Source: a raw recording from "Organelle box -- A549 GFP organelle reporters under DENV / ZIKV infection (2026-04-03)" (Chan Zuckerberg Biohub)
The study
Live human A549 lung adenocarcinoma cells, each well carrying one GFP-tagged organelle marker, were imaged in 3D every 6 hours on a spinning-disk confocal in two uninfected wells, one Dengue-virus well and one Zika-virus well per marker.

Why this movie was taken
It is one of many fields in a systematic collection comparing organelles with and without infection, and was not chosen for what it shows. This is an uninfected control, well B4. Two grey panels show one field. Left: GFP-tagged RPL36, a marker for ribosomes, as the archive's maximum projection, which may not span the cells' whole depth; shown with gamma 0.7, and the brightest parts can saturate. Right: label-free phase, one plane. Scale 0.352 µm per pixel. There are only 4 frames, at 0, 6, 12 and 18 h after the first frame, so cells can move, divide or detach unseen between frames. In infected wells, filming began a few hours after virus was added. Contrast is fixed; bleaching, drift and focus are not corrected. Fields of one well may overlap. The predicted nucleus and membrane channels are not shown.

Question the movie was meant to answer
Without virus, what do the RPL36 signal and the cells' number, shape and arrangement look like over 18 h, as a baseline for the infected wells?

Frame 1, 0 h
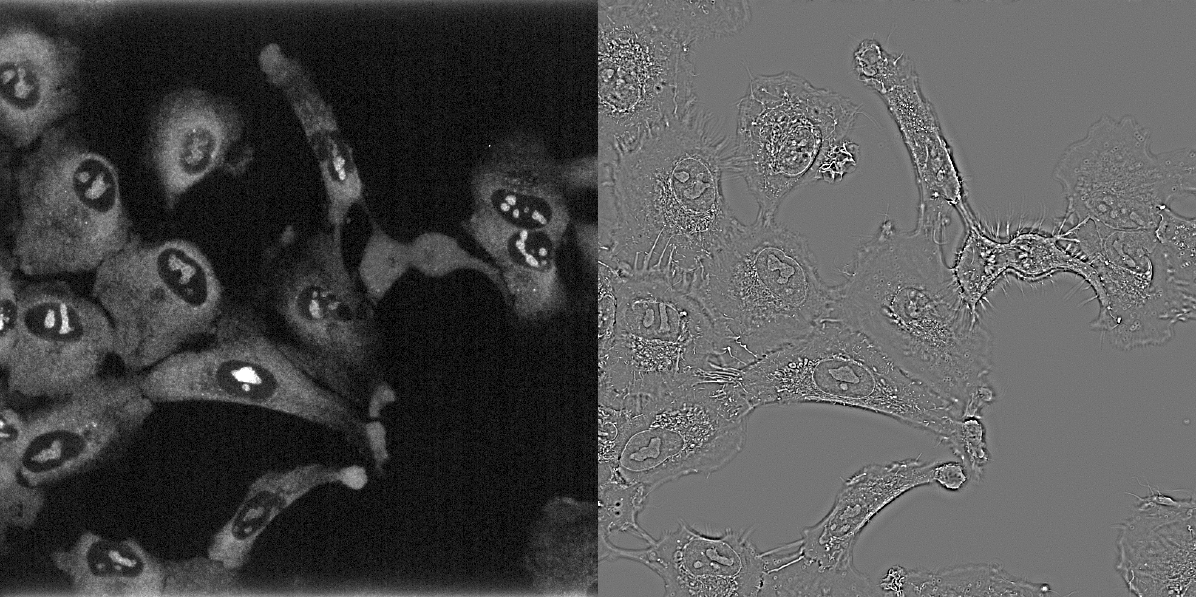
These A549 lung carcinoma cells are making and using ribosomes, and GFP-RPL36 shows both ends of that pathway. RPL36 is a large-subunit protein; from other work, most ribosomal proteins join precursor rRNA in the nucleolus [PMC4897761], and pre-60S particles then leave for the cytoplasm. Here it fills compact, irregular nucleoli, one to several per nucleus, and spreads through the cytoplasm, while the nucleoplasm between stays dark, as expected if little of the protein lingers in transit. Nucleolar signal differs at least 2.5-fold between neighbours, probably reflecting differences in ribosome production or tag expression; the brightest saturates. In one upper cell the nucleolus is no brighter than the cytoplasm and the nucleoplasm is hazier than in its neighbours, perhaps because cytoplasm above or below the nucleus adds to the projection.

Flavivirus protein synthesis depends on host 60S production [PMC10128003], so this uninfected well sets the baseline for RPL36 distribution, cell number and shape. The population is subconfluent: broad, flat cells touch on one side, while others stretch into spindles across open substrate. One narrow, waisted body is probably two daughter cells finishing division. Its two lobes carry even RPL36 with no nucleolus, each has a small RPL36-poor zone beside the waist that could be a re-forming nucleus, and fine spikes like retraction fibres fringe both. A retracting cell remains possible. All clearly visible nuclei elsewhere are in interphase, with intact nucleoli.

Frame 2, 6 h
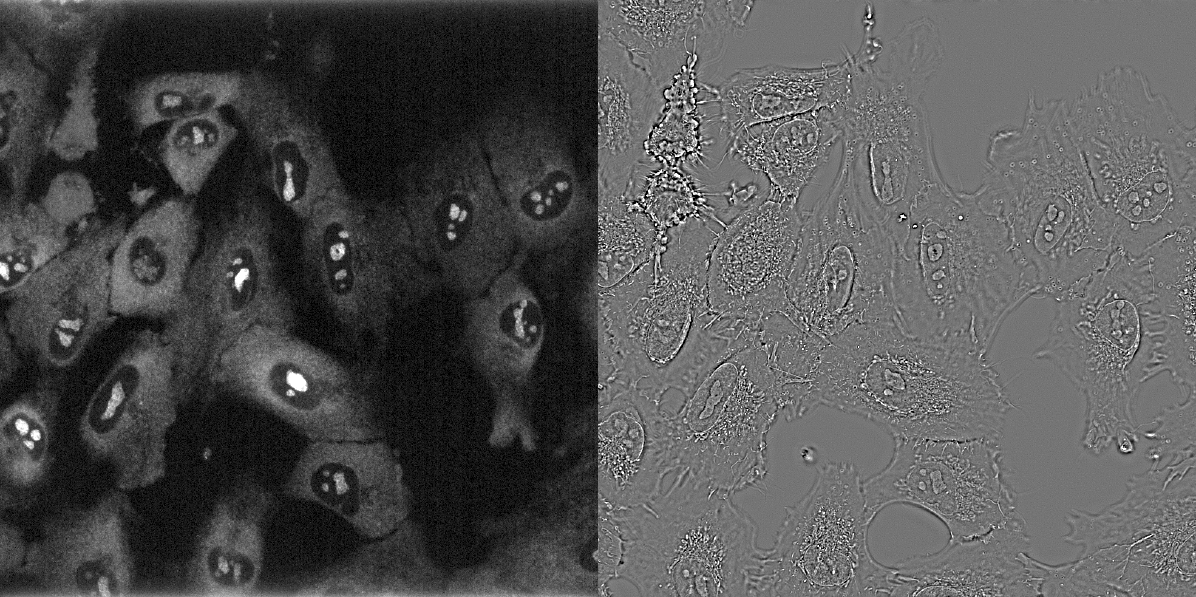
The cells are spreading and migrating into open substrate while ribosome production continues, and cell-free area falls from roughly 37% to 17% of the field. The spindles and the waisted, spiked body are gone, and broad, thin cells now bridge much of the gap. The cell with the brightest nucleolus, probably the same one, has shifted about 18 µm, whereas many neighbours cannot be matched across 6 h. Visible nuclei rise from about 15 to 19, through migration, division or both. Two small, touching cells with small nuclei could be recent daughters, but no division was seen.

RPL36 keeps its nucleolar and cytoplasmic pattern. Below that pair, one cell has a nucleolus slightly dimmer than its cytoplasm although its nucleoplasm is dark, so low nucleolar enrichment can be real and not just a haze of overlying cytoplasm. It lies about 40 µm from where the dim upper cell was, too far to identify the two with confidence.

Nearby, two rough, spiky bodies face each other across a narrow bridge, with even RPL36, no nucleolus, and a small RPL36-poor zone at each facing end. This mirrored arrangement, like the waisted body at 0 h, makes daughters finishing division before nucleoli re-form the likeliest reading. In other cells, retraction fibres left by mitotic rounding guide such daughters as they respread [PMC7614879], but detaching interphase cells leave them too [PMC10165398], so retraction or death is not excluded.

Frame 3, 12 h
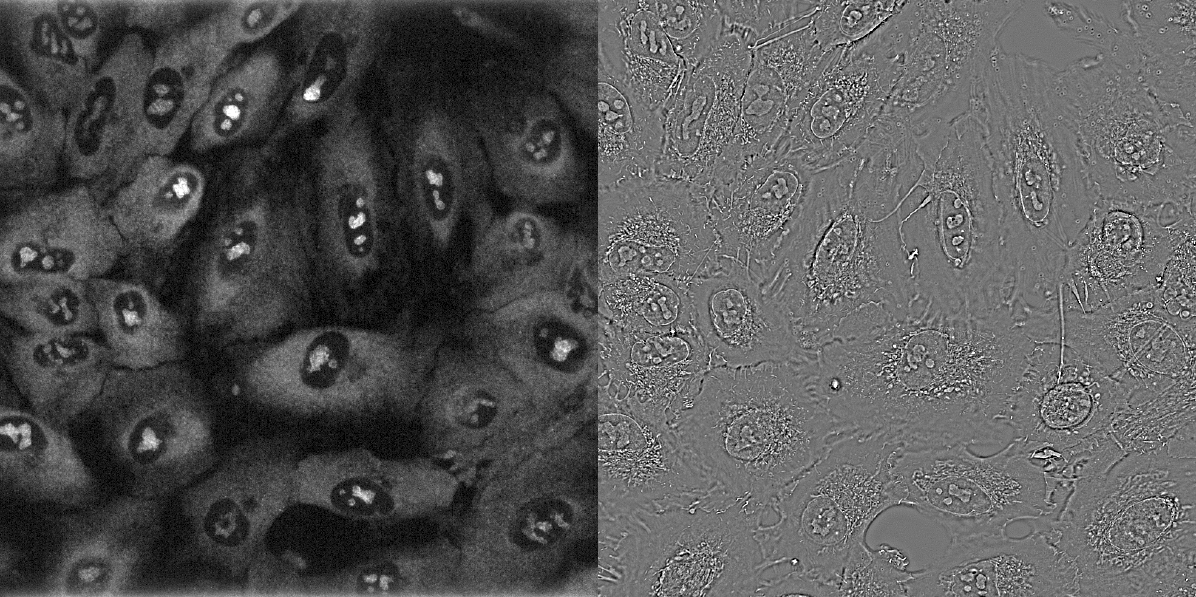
The cells have moved and multiplied toward confluence, with thin lamellae closing most of the gap; a small hole persists near the bottom. Visible nuclei rise from about 19 to 29, although divisions in the field cannot be separated from immigration.

At least three cells can probably be followed by their nucleolar arrangement: the one with nucleoli in a row, the central one with one large and two small, and the formerly brightest. Nucleoli disassemble in open mitosis [PMC4032110], so these probably stayed in interphase. RPL36 has fallen by at least a third in the central cell's main nucleolus and by about half or more in the formerly brightest (both saturated before), while their cytoplasm changed little and the row's nucleoli stayed similar. That argues against uniform bleaching. Ribosome assembly may have slowed or export quickened there, though focus could contribute.

The spiky bodies are gone, and cells with small nuclei and formed nucleoli lie a few tens of micrometres below. This fits respreading after division better than death, though they could also have moved out or detached. At right, two cells have compact nuclei and dim nucleoli, and one sits at the end of a straight fibre about 45 µm long. They could be recently divided or retracting; no mitotic figure is visible.

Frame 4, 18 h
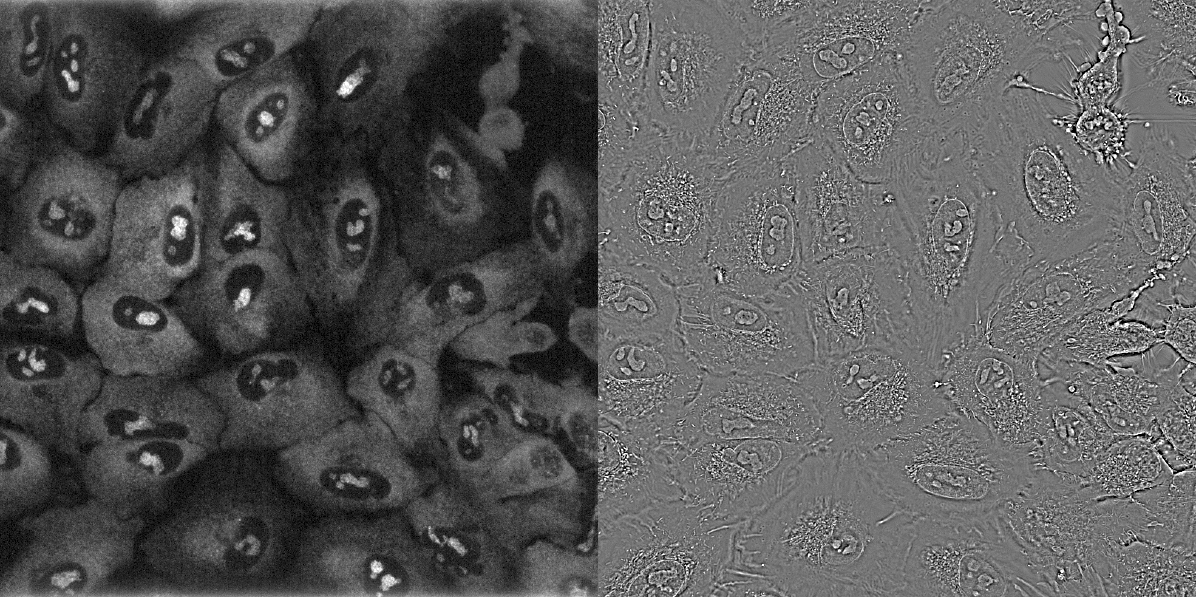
The population has become a nearly continuous sheet on the left and centre, where cells meet along polygonal borders and the small bottom hole has closed. The right side goes the other way: cells that had spread there have been replaced by, or have become, small narrow cells with finger-like processes and small openings between them. Several of these have small nuclei, with faint, speckled nucleoli and poor contrast against the cytoplasm, as expected if they divided recently and their nucleoli are still re-forming.

At upper right a two-lobed, spiky body with a beaded tail trails long straight fibres. Its RPL36 is fairly even with no clear nucleolus, and a faint RPL36-poor zone lies in the lobe below the neck, facing the other lobe. It repeats the paired form seen at 0 and 6 h, so daughters finishing division are again the likeliest reading, with retraction or early death still possible. Finding such cells without virus warns against reading them automatically as viral damage.

Most nuclei keep bright nucleoli in dark nucleoplasm. The cell with nucleoli in a row is still recognisable, so it probably has not divided, but its nucleoli have dimmed by about 40% while its cytoplasm has not. Nucleolar RPL36 therefore varies over hours in uninfected cells, perhaps through changing ribosome assembly or focus. Several nuclei are lobed, and no metaphase or anaphase figure is evident.

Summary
These A549 cells make ribosomes continuously, and GFP-RPL36 marks both ends of that work. From other work, most ribosomal proteins join precursor rRNA in the nucleolus [PMC4897761], and large subunits are then exported to the cytoplasm. Here RPL36 fills irregular nucleoli and the cytoplasm, leaving most nucleoplasm dark, at every time point.

At 0 h the population is subconfluent, with broad flat cells beside spindles and a waisted, spiked two-lobed body. By 6 h spreading cells have bridged much of the gap, and two spiky bodies face each other without nucleoli. By 12 h those bodies are gone and thin lamellae nearly close the field. By 18 h the left and centre form a polygonal sheet, while the right has small narrow cells, small openings and another two-lobed spiky body. Visible nuclei rise from about 15 to 19, 29 and 33. Division and immigration probably both contribute; no metaphase or anaphase was caught, but the paired bodies at 0, 6 and 18 h are probably late divisions.

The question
The movie answers this partly. All four frames show a stable baseline pattern: bright nucleoli, usually dark nucleoplasm and diffuse cytoplasmic RPL36, with large differences between cells. Nuclei in the field roughly double, and cells go from scattered and spindle-shaped (0 h) to mostly packed and polygonal (12 and 18 h). Uninfected cells can also look spiky and lack nucleoli (0, 6 and 18 h), probably mostly around division, and such cells also occur in other uninfected fields of this set. Nucleolar brightness can change within 6 h (6 to 12 h and 12 to 18 h), so neither feature alone indicates infection. Six-hour gaps hide most divisions, deaths and identities. Saturation and the limited projection prevent precise intensity comparison, and one field cannot represent the well.

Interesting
1. Nucleolar RPL36 fell by at least a third to a half in two probably tracked cells between 6 and 12 h, then by about 40% in the cell with nucleoli in a row by 18 h, while their cytoplasm changed little. Ribosome assembly may fluctuate, or slow as cells crowd. Confidence is low, because focus and tracking could contribute. Full z-stacks every 10 minutes with nascent-rRNA labelling would test this.

2. A few nuclei have poor contrast with their cytoplasm: one upper cell at 0 h, and some on the right at 18 h. They could hold unassembled RPL36 or subunits awaiting export, be newly re-formed after mitosis, or lie beneath cytoplasm. Several of the 18 h ones are small, with faint speckled nucleoli, which favours recent division. The appearance is clear, its cause uncertain. Single optical sections with a cell-cycle reporter and fibrillarin would separate these.

3. Paired spiky bodies with fairly even RPL36 and no clear nucleolus appear at 0, 6 and 18 h, and the earlier ones are gone by the next frame. At 0 and 6 h both members carry a small RPL36-poor zone where they face each other, as two re-forming nuclei would. Late division is therefore likeliest, with moderate confidence; retraction and death are less likely but not excluded, because detaching interphase cells also leave retraction fibres [PMC10165398]. Faster imaging with a DNA dye and a caspase reporter would decide.

